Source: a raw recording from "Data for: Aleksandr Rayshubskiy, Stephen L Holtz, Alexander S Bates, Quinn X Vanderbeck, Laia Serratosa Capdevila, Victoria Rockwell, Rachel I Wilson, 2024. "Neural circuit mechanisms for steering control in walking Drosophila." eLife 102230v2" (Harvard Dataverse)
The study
The paper concerns how neural circuits control steering in walking Drosophila. The deposit's imaging set has 177 trials of 60.5 s from four experimental and four control flies.

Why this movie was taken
It is one trial (experimental fly 23, trial 21) of that set, not chosen for its content. Labels suggest GCaMP6f in E-PG compass neurons and the ATP-gated channel P2X2 in P-EN1 neurons, with puffs (presumably ATP) meant to activate P-EN1; controls lack the P-EN1 driver. All this is inferred. Two-photon imaging of the central complex; the neuropil is not named. Top: green, channel 1 (inferred GCaMP6f); magenta, red detector, source unknown. Bottom: green dF/F of the same field, black-red-yellow-white for 0 to 1.9, relative to each pixel's 20th percentile. 250 frames, 0.2421 s each. Inferred puffs at 8.4, 39.6, 43.8 and 55.9 s; dose and site not recorded. Each frame averages 3 volumes of 16 planes, so depths overlap. Smoothed, contrast fixed within the movie, no motion correction, so brain movement can alter dF/F. Scale and orientation unknown; walking not shown.

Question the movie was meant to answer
Does the green signal change in brightness or position over the trial, and is any change related in time to the puffs?

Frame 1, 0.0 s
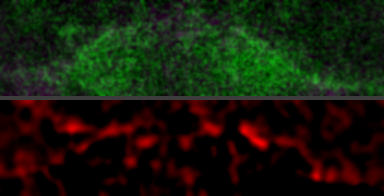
E-PG neurons, here probably carrying GCaMP6f, are the fly's compass cells. In other work, their dendrites in the ellipsoid body hold one bump of activity that tracks heading, and their axons carry it to the protocerebral bridge as matching peaks on the left and right. P-EN1 neurons receive that bridge signal along with turning input, and project back to neighbouring sectors of the ellipsoid body, so stronger drive on one side rotates the bump as the fly turns (PMC5440168). Flies normally lack P2X2, so ATP should depolarize only P-EN1 cells that express it. A puff, the first inferred at 8.4 s, therefore asks whether pushing P-EN1 makes the compass jump.

Before any puff, the E-PG arbors show resting calcium without a clear bump. GCaMP fills two broad lobes joined by a shallow arch around a dimmer middle, which best suits the upper part of the donut-shaped ellipsoid body with the rest cropped away; another fly with the same label shows a fuller ring around a dark centre. The neuropil is still not named. Raised dF/F is modest and scattered, strongest in a short strip on the upper flank of one lobe, with weaker patches on the other. These could be weak E-PG activity, but because they follow the tissue's edge and the lobe interiors stay near baseline, a slight brain shift is the likelier cause.

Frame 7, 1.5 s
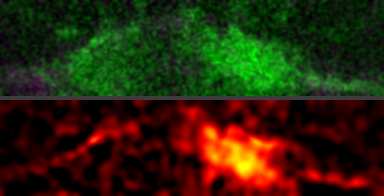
E-PG neurons in one lobe become strongly active, forming the first clear patch of calcium activity almost 7 s before the first inferred puff, so the circuit probably produced it spontaneously. The lobe's interior begins to rise by 1.2 s and by 1.5 s reaches a dF/F of about 1.3 at its core, with matching brightening in the GCaMP image. Such a rise over roughly half a second suits a burst of E-PG firing, perhaps a heading bump forming or strengthening as the fly moves, though walking is not shown. The tissue is settling downward during this rise, but a shift of a few pixels cannot brighten the whole interior of one lobe and spare the other. Shift is the likely cause of the thin bands along both lobes' upper edges, which are strongest when the tissue rides highest, around 0.7 s, and fade as it settles.

The other lobe's interior stays near baseline. One-sided activity suits a single ellipsoid-body bump rather than the paired peaks expected in the bridge.

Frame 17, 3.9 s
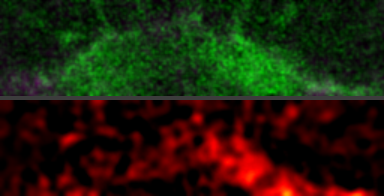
The E-PG burst peaks and then subsides, all before the first inferred puff, so this lobe can produce a large transient without P-EN1 stimulation. Calcium climbs from 1.5 s to a peak at 1.9 s, when dF/F reaches or exceeds the 1.9 ceiling across the lobe's core. It then falls more gradually, to a lobe average of about 0.4 by 3.9 s. GCaMP6f usually clears within a few hundred milliseconds, so a two-second decline suggests that firing tapered rather than stopped abruptly.

The core stays in place while it fades, and the other lobe shows no comparable rise, so the activity did not visibly pass across. The bump may have weakened, since in other work its amplitude grows when flies walk faster (PMC5440168) and slower walking could shrink it, or it may have moved to E-PG arbors beyond the cropped edge. By 3.9 s the strongest remaining signal lies on the lobe's outer, lower side, which hints at such a move, but the tissue has also sunk slightly, so brain shift could contribute.

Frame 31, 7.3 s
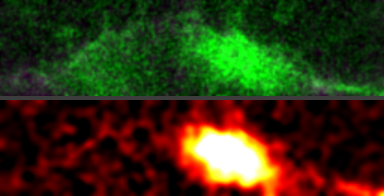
The E-PG neurons hold a weak patch of activity in the same lobe and then fire a second, stronger burst there, again before the first inferred puff. From about 4.4 to 6.3 s the lobe's dF/F stays between roughly 0.3 and 0.5, without returning to the near-zero level it had at the start. It then climbs to about 1.3 in the core by 6.8 s and passes the 1.9 ceiling across most of the core by 7.3 s. If the puff timing is right, P-EN1 stimulation cannot have started this rise, so any response at 8.4 s must be judged against an already active lobe.

The lingering signal suggests that a weak bump persisted between bursts, and that recurrent excitation in the compass network rebuilt it, perhaps as walking or turning resumed. The patch lies slightly nearer the midline than the fading signal at 3.9 s, so a partly different set of E-PG arbors may be active. The outer signal faded after 3.9 s without leading a clear shift, which weakens my suggestion that the bump left the field that way. The other lobe stays near baseline, still favouring a single bump.

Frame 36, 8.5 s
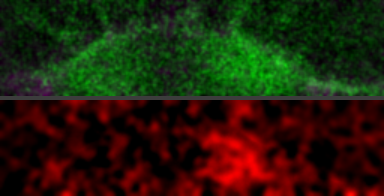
The E-PG burst shuts off where it arose, and the shutdown begins before the inferred puff at 8.4 s, so stimulating P-EN1 did not start it. Calcium stays above the display ceiling in the lobe's core through 7.8 s, then the lobe's average dF/F falls to about 1.5 at 8.0 s, 1.0 at 8.3 s and 0.4 at 8.5 s, leaving only a diffuse patch. The first burst took about two seconds to fade; this faster fall is closer to GCaMP6f's own clearance, so firing probably stopped more abruptly. Loss of walking-related drive or inhibition from other compass-circuit neurons could do this, but neither is recorded.

The decline steepens as it proceeds, and its largest fractional loss, more than half, falls in the first frame after the puff. P-EN1 stimulation may therefore have hastened a shutdown already under way, although the earlier drops make that uncertain. The active patch shrinks without travelling, and the other lobe stays near baseline, so no displaced bump has appeared yet. The 8.5 s frame may be too early to show one.

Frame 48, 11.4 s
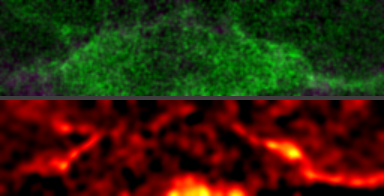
Within about half a second of the inferred puff, E-PG activity leaves the formerly active lobe and appears at another site, as expected if driving P-EN1 made the bump jump. By 8.7 s GCaMP fluorescence has nearly doubled in one frame in a patch between the lobes, cut off by the field's lower edge. Its dF/F nears the ceiling by 9.0 s, and a weaker signal averaging about 0.6 extends into the lower part of the opposite lobe. The old lobe is near baseline by 9.2 s. No activity is seen travelling between the sites, but the patch probably lies on a part of the ring that the crop mostly hides, so a rapid rotation out of view remains possible.

Brain movement does not explain this onset, because the tissue stays within about a pixel of its position before the puff until 9.5 s. Movement matters later: the patch dims to about 0.6 as the tissue sinks around 10.8 s, and recovers to about 1.0 as it rises at 11.4 s, when bands appear along both lobes' upper margins. The signal along the lower edge beneath the outer process at 10.9 s is also better explained by sinking. The timing and place therefore support a puff response, although the lobe had begun to fade beforehand.

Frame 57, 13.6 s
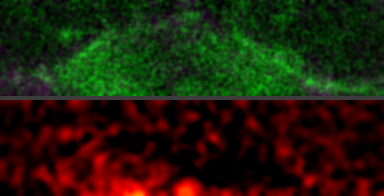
E-PG activity persists between the lobes and flares again in the lower part of the lobe opposite the outer process, a region that first lit alongside the midline patch just after the puff. The midline signal falls from an average dF/F near 1.1 at 11.7 s to about 0.4 at 12.9 s, then recovers to about 0.5. Over the same second, the opposite lobe's lower interior climbs from about 0.1 to 0.5, with peaks near 1.1 at the cropped edge by 13.4 to 13.6 s. The lobe on the outer-process side stays near baseline.

Brain movement explains some of the first half of this change: the marginal bands and the midline patch weaken together as the tissue settles between 11.7 and 13.4 s. The new signal is better evidence for firing, because it is broad, lies inside the lobe, and grows while the tissue settles lower, which should not lift neuropil into view. Since both sites are active together, this looks less like a bump travelling sideways than one displaced, broad bump whose strength varies along its width. Most of it probably lies beyond the cropped edge.

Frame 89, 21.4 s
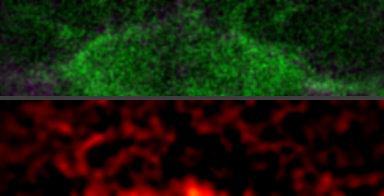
E-PG activity stays confined to the lower edge of the field, flaring and fading between the midline and the neighbouring lobe, with no puff inferred in this interval. The lobe signal seen at 13.6 s is largely gone by 14.8 s. It returns at 16.8 to 17.5 s, when peaks reach a dF/F of about 1.3 with faint matching GCaMP brightening, then weakens and lies closer to the midline at 18.7 s. Little remains at 20.2 s, and by 21.4 s a compact midline patch is back near 1.0.

This looks like a displaced bump waxing and waning in place, probably with its centre beyond the cropped edge. The tissue holds its height to within a few pixels, and the midline signal does not follow its small movements, so motion explains little of the flicker. The thin marginal bands, including the arc along the opposite lobe at 21.4 s, are more likely to be motion.

The formerly active lobe's interior stays near baseline throughout. The midline flares average at most about 0.6, less than half the peak just after the puff, and no such activity was seen there before 8.4 s. They therefore read best as the continuation of the displaced state. In other work, a bump made to jump by local stimulation of compass neurons can persist at its new position through the network's own dynamics (PMC9286743).

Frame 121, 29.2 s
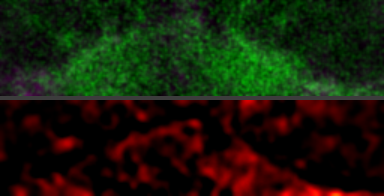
E-PG activity fades to a low level around the midline and then begins to return to the formerly active lobe, more than 20 s after the first inferred puff and about 10 s before the next. The midline patch drops to roughly half by 22.6 s, and a weak, broad glow flickers along the lower edge until about 27.2 s, spreading briefly into the opposite lobe near 24.8 s. The formerly active lobe begins to brighten by 28.4 s, and at 28.7 to 28.9 s its interior averages a dF/F of about 0.25, while the midline falls to baseline.

This handover suits a weak bump drifting back, probably with heading, but a new rise in place fits equally well. The interior rise begins while the tissue is steady, so it is probably E-PG firing. The tissue then sinks by several pixels at 29.2 s, which better explains the strong signal beneath the outer process. These E-PG arbors therefore remained excitable after the puff, and their long silence was not permanent.

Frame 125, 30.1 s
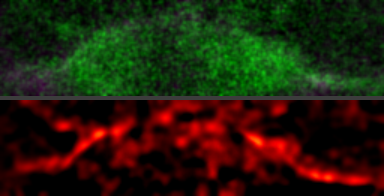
The E-PG arbors in the formerly active lobe do not build their weak return into a burst. Interior dF/F averages only 0.2 to 0.3 from 29.2 s to 30.1 s, whereas the second burst reached about 1.3 at its core within half a second. The drive was probably too weak to trigger the recurrent excitation that I suggested sustains a full bump.

A large brain movement then dominates. The tissue stays low through 29.6 s, then the tissue and the outer process ride up within one frame by 29.9 s. Raised dF/F appears along the opposite lobe's upper flank and follows the process upward, and by 30.1 s a short strip near 1.0 marks the formerly active lobe's margin too. Thin signals on both outlines suit displaced edges better than synchronized E-PG firing. The fly may have moved its body, but that is a guess. The interior signal changes little between the low and high positions, so it is probably weak activity rather than a product of the shift.

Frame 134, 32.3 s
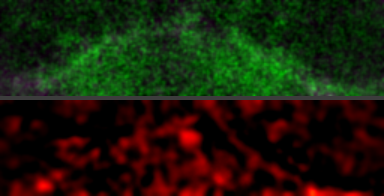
The E-PG arbors in view fall nearly quiet, with no bump left in either lobe and the next inferred puff still about 7 s away. The formerly active lobe keeps a patchy interior signal at 30.6 s, but this fades along with both marginal bands over the next half second. By 31.6 s only scattered, low dF/F remains. E-PG firing was probably too weak to sustain a bump, or the bump now lies in arbors beyond the cropped edge.

The bands disappear as the tissue settles from its upward shift, which supports motion as their cause. By 32.3 s the outer process has sunk further and signal reappears beneath it, much as at 29.2 s, yet the lobe's interior now stays low. A similar downward shift therefore does not by itself reproduce the earlier interior rise, which strengthens the case that it included real activity. A small midline spot at 32.3 s is too brief and weak to count as a new bump.

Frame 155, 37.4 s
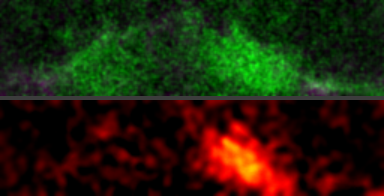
The E-PG neurons of the formerly active lobe fire their third burst, about 2 s before the next inferred puff, so P-EN1 stimulation probably did not trigger it. After 32.3 s the lobe stays low apart from brief weak rises, to an average dF/F of about 0.3 at 33.8 s and 0.4 at 35.2 s, each mostly gone within half a second. Between 36.4 and 37.4 s its core then climbs to a dF/F of about 1.2, with clear GCaMP brightening. Brain shift is a poor explanation, because the outline and outer process hardly move and the other lobe stays near baseline.

The activity appears in place, with no patch seen approaching from the midline. Failed rises followed by a full one suit recurrent excitation re-forming a bump once drive is strong enough, perhaps as the fly starts walking, though a fast jump from arbors beyond the field remains possible. A burst in the same lobe so long after the first puff argues against lasting silencing of these arbors. The 39.6 s puff may therefore meet an active bump, as the first one did.

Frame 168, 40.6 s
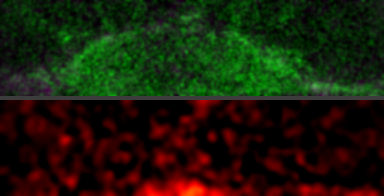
The E-PG bump drifts toward the midline, then collapses just after the second inferred puff as activity reappears elsewhere, repeating the sequence seen after the first. The third burst falters, with dF/F halving at 37.9 s, then recovers to about 1.5 or more by 38.9 s. Its midline side strengthens while its outer, lower part fades, moving the patch toward the crown of the arch until 39.4 s. That drift precedes any P-EN1 effect and would suit natural heading updating.

The burst is still strong when the puff arrives: the core reaches about 1.5 at 39.6 s and is no weaker at 39.8 s. It then averages about 0.4 at 40.1 s and is near baseline by 40.3 s. Meanwhile a patch emerges between the lobes at the cropped lower edge, faint at 40.1 s and near 1.1 at its peak by 40.6 s, without a visible path from the old site. The tissue hardly moves, so brain shift is a poor explanation. The earlier drift ran toward the arch and the new patch lies on the other side of the dim middle, so it does not simply continue that drift. The abrupt repeat makes a P-EN1-driven jump more plausible, although part of the ring is out of view.

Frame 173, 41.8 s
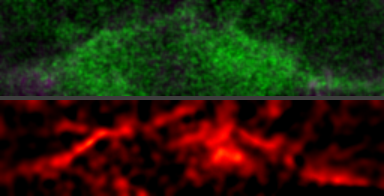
The E-PG activity near the midline is short-lived, and a new signal then builds in the formerly active lobe, about 2 s after the inferred 39.6 s puff. The midline patch peaks near 1.2 at 40.8 s and mostly fades by 41.3 s. Diffuse dF/F appears on that lobe's midline side as it fades, and by 41.8 s reaches about 0.9 in the interior, with GCaMP brightening.

This sequence would suit a displaced bump returning. In other work, flies often turn back toward their goal after a sudden rotation of the virtual scene that reads as a heading change (PMC10881397), but walking is not shown here, and local re-ignition would look similar. After the first puff, no such quick return was seen, so this is not yet a consistent response.

Brain movement complicates this interval. The tissue slips sideways at 41.3 to 41.5 s, which could produce much of the first signal on the lobe's midline side, and then rides up at 41.8 s, which better explains the sharp bands along the opposite lobe's flank and the outer process. The broad interior core at 41.8 s still favours some real E-PG firing.

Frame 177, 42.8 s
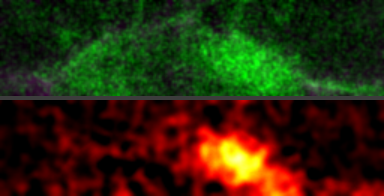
The E-PG neurons in the formerly active lobe ignite into a fourth full burst, about 2.5 s after the 39.6 s puff and a second before the next. Calcium doubles within half a second: dF/F rises from about 0.9 in a small core to roughly 1.4 at 42.0 s, then approaches the 1.9 ceiling across most of the lobe by 42.3 s, with clear GCaMP brightening. The marginal bands fade as the lobe intensifies, so the rise noted at 41.8 s was real firing rather than mainly brain shift. Such steep growth again suits recurrent excitation.

The active zone then shifts outward: its midline side leads at 42.0 s but weakens to about 1.1 by 42.8 s, while signal reaches the lobe's outer, lower edge. This reverses the drift before the second puff, and probably reflects heading updating or a bump returning past its old position, though slight sinking of the tissue may contribute. Earlier bursts began without puffs, so a rebound from P-EN1 stimulation remains unproven.

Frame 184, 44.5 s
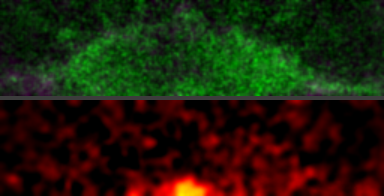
The E-PG bump collapses in its lobe and reappears near the midline after the 43.8 s inferred puff, the third such sequence and the clearest so far. The burst regains its strength, passing the 1.9 ceiling at 43.2 s and still near 1.7 at 43.7 s. Its centre keeps moving outward until 43.5 s as the midline side weakens, continuing the shift seen by 42.8 s. After the puff, the lobe is still bright at 44.0 s, then dF/F falls to about 1.2 at its core by 44.2 s, when a midline signal first appears. By 44.5 s the lobe is near baseline and a compact patch near 1.3 sits between the lobes at the cropped edge.

P-EN1 drive probably excites E-PG neurons at the new site, while inhibition within the compass network silences the old one. No patch travels between them, which favours a jump, though a rapid rotation through the cropped part of the ring is not excluded. The tissue does not move and marginal bands are absent, so motion is a weak rival. The last drop loses over four-fifths of the signal in one frame, fast even for GCaMP6f. Some decline preceded the puff, and this fly alone cannot exclude ATP or pressure effects.

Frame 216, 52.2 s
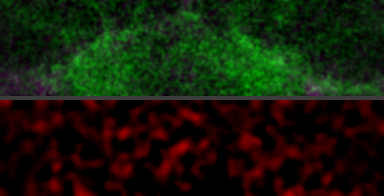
The E-PG activity that appeared near the midline after the 43.8 s puff fades within about 3 s, and the formerly active lobe recovers only weakly, without another full burst. The midline patch holds near its peak through 45.2 s, falls to about 0.8 by 45.7 s and is gone by 47.1 s, when weak dF/F averaging about 0.3 spreads through the lobe's interior. It flickers at that level from 48.4 to 49.3 s, and has largely faded by 49.6 s, when a weak patch sits at the cropped edge toward the opposite lobe. The lobe's midline side then rises again to an average near 0.4 at 51.0 s, but both lobes are near baseline by 52.2 s.

A weak bump moving between these sites, or flickering at each, would fit. A return after the puff resembles the one after 39.6 s, but without ignition, perhaps because walking-related drive was low. Brain movement is frequent here: the tissue rides up around 45.4 s and 49.1 s, then drops and slips sideways at 49.8 to 50.1 s, so the signals then are uncertain. The weak interior rises at 46.9 to 47.1 s and 51.0 s came with the tissue close to its usual place and are more trustworthy. The final inferred puff may therefore meet a quiet network.

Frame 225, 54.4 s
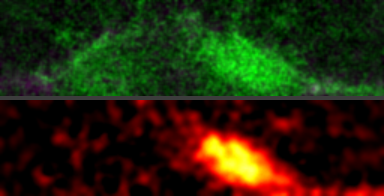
The E-PG neurons of the formerly active lobe ignite a fifth burst about 1.5 s before the final inferred puff, so P-EN1 stimulation probably did not start it. That overturns my suggestion at 52.2 s that this puff may meet a quiet network.

The burst follows a failed start. Weak interior activity, dF/F about 0.6, appears at 53.0 s but is near baseline by 53.7 s. A compact focus near 0.8 then forms at the lobe's midline side at 53.9 s, and by 54.4 s the core reaches about 1.5, with clear GCaMP brightening. This failure followed by steep growth suits a network with an ignition threshold, where recurrent excitation sustains a bump only if drive is strong enough.

The midline-side start hints at outward spread, but simultaneous recruitment across the lobe is also possible. The lobe outline hardly moves and the opposite lobe stays low, arguing against brain shift, though slight motion could contribute to the signal beneath the outer process.

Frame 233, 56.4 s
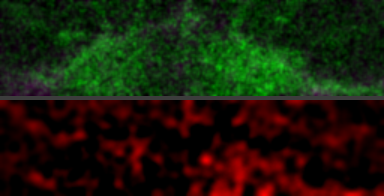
The E-PG burst flares twice, begins to wane, and collapses in place around the final inferred puff at 55.9 s, the fourth such shutdown. The lobe's core strengthens to about 1.7 by 54.7 s, dips to roughly 1.0 at 55.2 s, and recovers to about 1.7 at 55.4 s. It is near 1.5 at 55.6 s, already weaker in the 55.9 s frame that contains the puff, about 0.6 by 56.1 s and near baseline by 56.4 s.

The dip shows that the signal can drop sharply without a puff. It begins at 54.9 s while the tissue is steady, so the first fall was probably real and recurrent excitation may have restored the burst, but the tissue sinks by several pixels at 55.2 to 55.4 s, so the rapid rebound could partly be a shift. After the puff there is no rebound, which would suit P-EN1 drive pulling the network away from this bump position. Because the decline had begun, the puff may have finished rather than started it. No midline patch has appeared by 56.4 s, about half a second after the puff, so only the silencing half of the earlier sequence is visible so far.

All four inferred puffs met a burst in this lobe. If they were timed to such bursts, which is a guess, some collapses would follow anyway because bursts here usually last only a few seconds.

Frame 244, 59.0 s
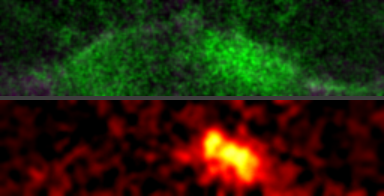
The E-PG network completes the sequence after the final inferred puff: activity appears near the midline little more than half a second later, then the formerly active lobe fires a sixth burst about 3 s after the puff. A patch between the lobes at the cropped edge is first clear at 56.6 s, is near 1.0 by 56.9 s and peaks at 57.1 s, with the tissue steady, so the half of the response missing at 56.4 s was only delayed. A midline patch has now followed all four puffs within about 0.3 to 0.6 s, and it was never as strong at other times, which strengthens the case for P-EN1 pushing the bump away.

The patch weakens through 57.8 s and is nearly gone by 58.3 s. Weak spots then appear on the lobe's midline side at 58.6 s, and by 59.0 s its dF/F reaches about 1.5 with clear GCaMP brightening. No path links the two sites, so local re-ignition fits as well as a returning bump. Full bursts followed the second and fourth puffs this quickly, but not the first or third, so recovery probably also depends on walking-related drive.

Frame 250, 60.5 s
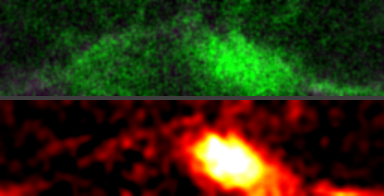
The E-PG neurons carry their sixth burst to full strength and are still firing when the trial ends, about 4.6 s after the last puff, so any silencing by P-EN1 stimulation was temporary. The lobe's dF/F drops from about 1.5 to 0.8 at 59.3 s, recovers by 59.5 s, and passes the 1.9 ceiling in the core at 59.8 s and again at 60.5 s. GCaMP brightening follows, and the other lobe's interior stays low. The dip resembles the one before the last puff: recurrent excitation may restore a faltering bump, though a brief depth shift could look similar. Signal beneath the outer process is better explained by slight sinking.

Across the trial, E-PG activity clearly changes in strength and place, often without puffs. All four puffs coincided with a collapse here and a midline patch within about 0.3 to 0.6 s. The first burst, the only full one to end without a puff, faded slowly without such a patch. In one trial each from two other experimental flies, every puff also moved the activity to nearly the same place, whereas nine puffs in a control fly's trial gave no consistent shift. That supports a P-EN1-driven jump, although the labels and puff times are inferred and walking is not recorded.

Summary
E-PG compass neurons normally hold one bump of activity that tracks heading, and P-EN1 neurons shift it as the fly turns. Here one lobe of E-PG arbors fired six bursts while the opposite lobe's interior mostly stayed near baseline, which suits a single bump in what is probably the upper part of the ellipsoid-body ring.

The first burst (1.2–3.9 s) faded slowly without a puff, leaving a weak signal until the second began at about 6.3 s. The second was already falling before the 8.4 s puff. At 8.7 s a patch appeared between the lobes at the cropped edge, and weaker activity lasted there until about 27 s. The old lobe brightened weakly from 28.4 s, then fell quiet.

The third burst (36.4–40.1 s), fourth (42.0–44.2 s) and fifth (54.2–56.1 s) each collapsed around a puff, followed by a midline patch. A sixth burst began near 58.8 s and was still strong at 60.5 s. Recurrent excitation probably sustained the bursts, while P-EN1 drive may have displaced them.

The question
Yes. The green signal changes in brightness and position, and part of this is related in time to the puffs. After all four, the active lobe was near baseline within about 0.8 s and a midline patch appeared about 0.3–0.6 s after the puff. The brain stayed within about a pixel of its place as each patch appeared (8.7, 40.3, 44.5, 56.6 s), so motion does not explain them. Midline signal was absent before the first puff, and at other times (as at 21.4 s) never reached half its 9.2 s peak.

The cause is less certain. Bursts began without puffs, and those at 8.4 and 55.9 s, and slightly at 43.8 s, were already declining; the burst at 39.6 s was not. Comparison supports P-EN1: in one trial each from two other experimental flies, all ten puffs moved activity to nearly the same place within each fly, whereas nine puffs in a control fly's trial gave no consistent shift. Puff times and genotypes are inferred, walking is not shown, and more control trials are needed.

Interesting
1. The midline patch reappears at nearly the same place after each puff, with no visible path from the lobe. Puffs may excite the same P-EN1 columns each time, or impose a fixed displacement. Moderate confidence, as the patch is cropped, a fast rotation could pass out of view, and every puff met the same lobe. Test: image the whole ring, puff at different bump positions, and move the pipette.

2. E-PG activity seems to have an ignition threshold: weak rises fail (28.4–30.6, 35.2, 53.0 s), whereas others grow steeply, and bursts recover from dips (54.9–55.2, 59.3 s). Recurrent excitation could explain this. Moderate to low confidence, since depth shifts could mimic dips. Test: faster, motion-corrected imaging with graded E-PG stimulation, and with recurrent partners silenced.

3. Displaced activity lasted about 19 s after the first puff, weakening with time, but only 1–3 s after the others, and full bursts returned within about 3 s after the second and fourth only. A displaced bump can persist through the network's own dynamics (PMC9286743), so the fly's turning may decide when it returns, or the lobe may rebound when drive is high. Low confidence with four puffs. Test: align many trials to measured turning and walking speed, with and without visual cues.

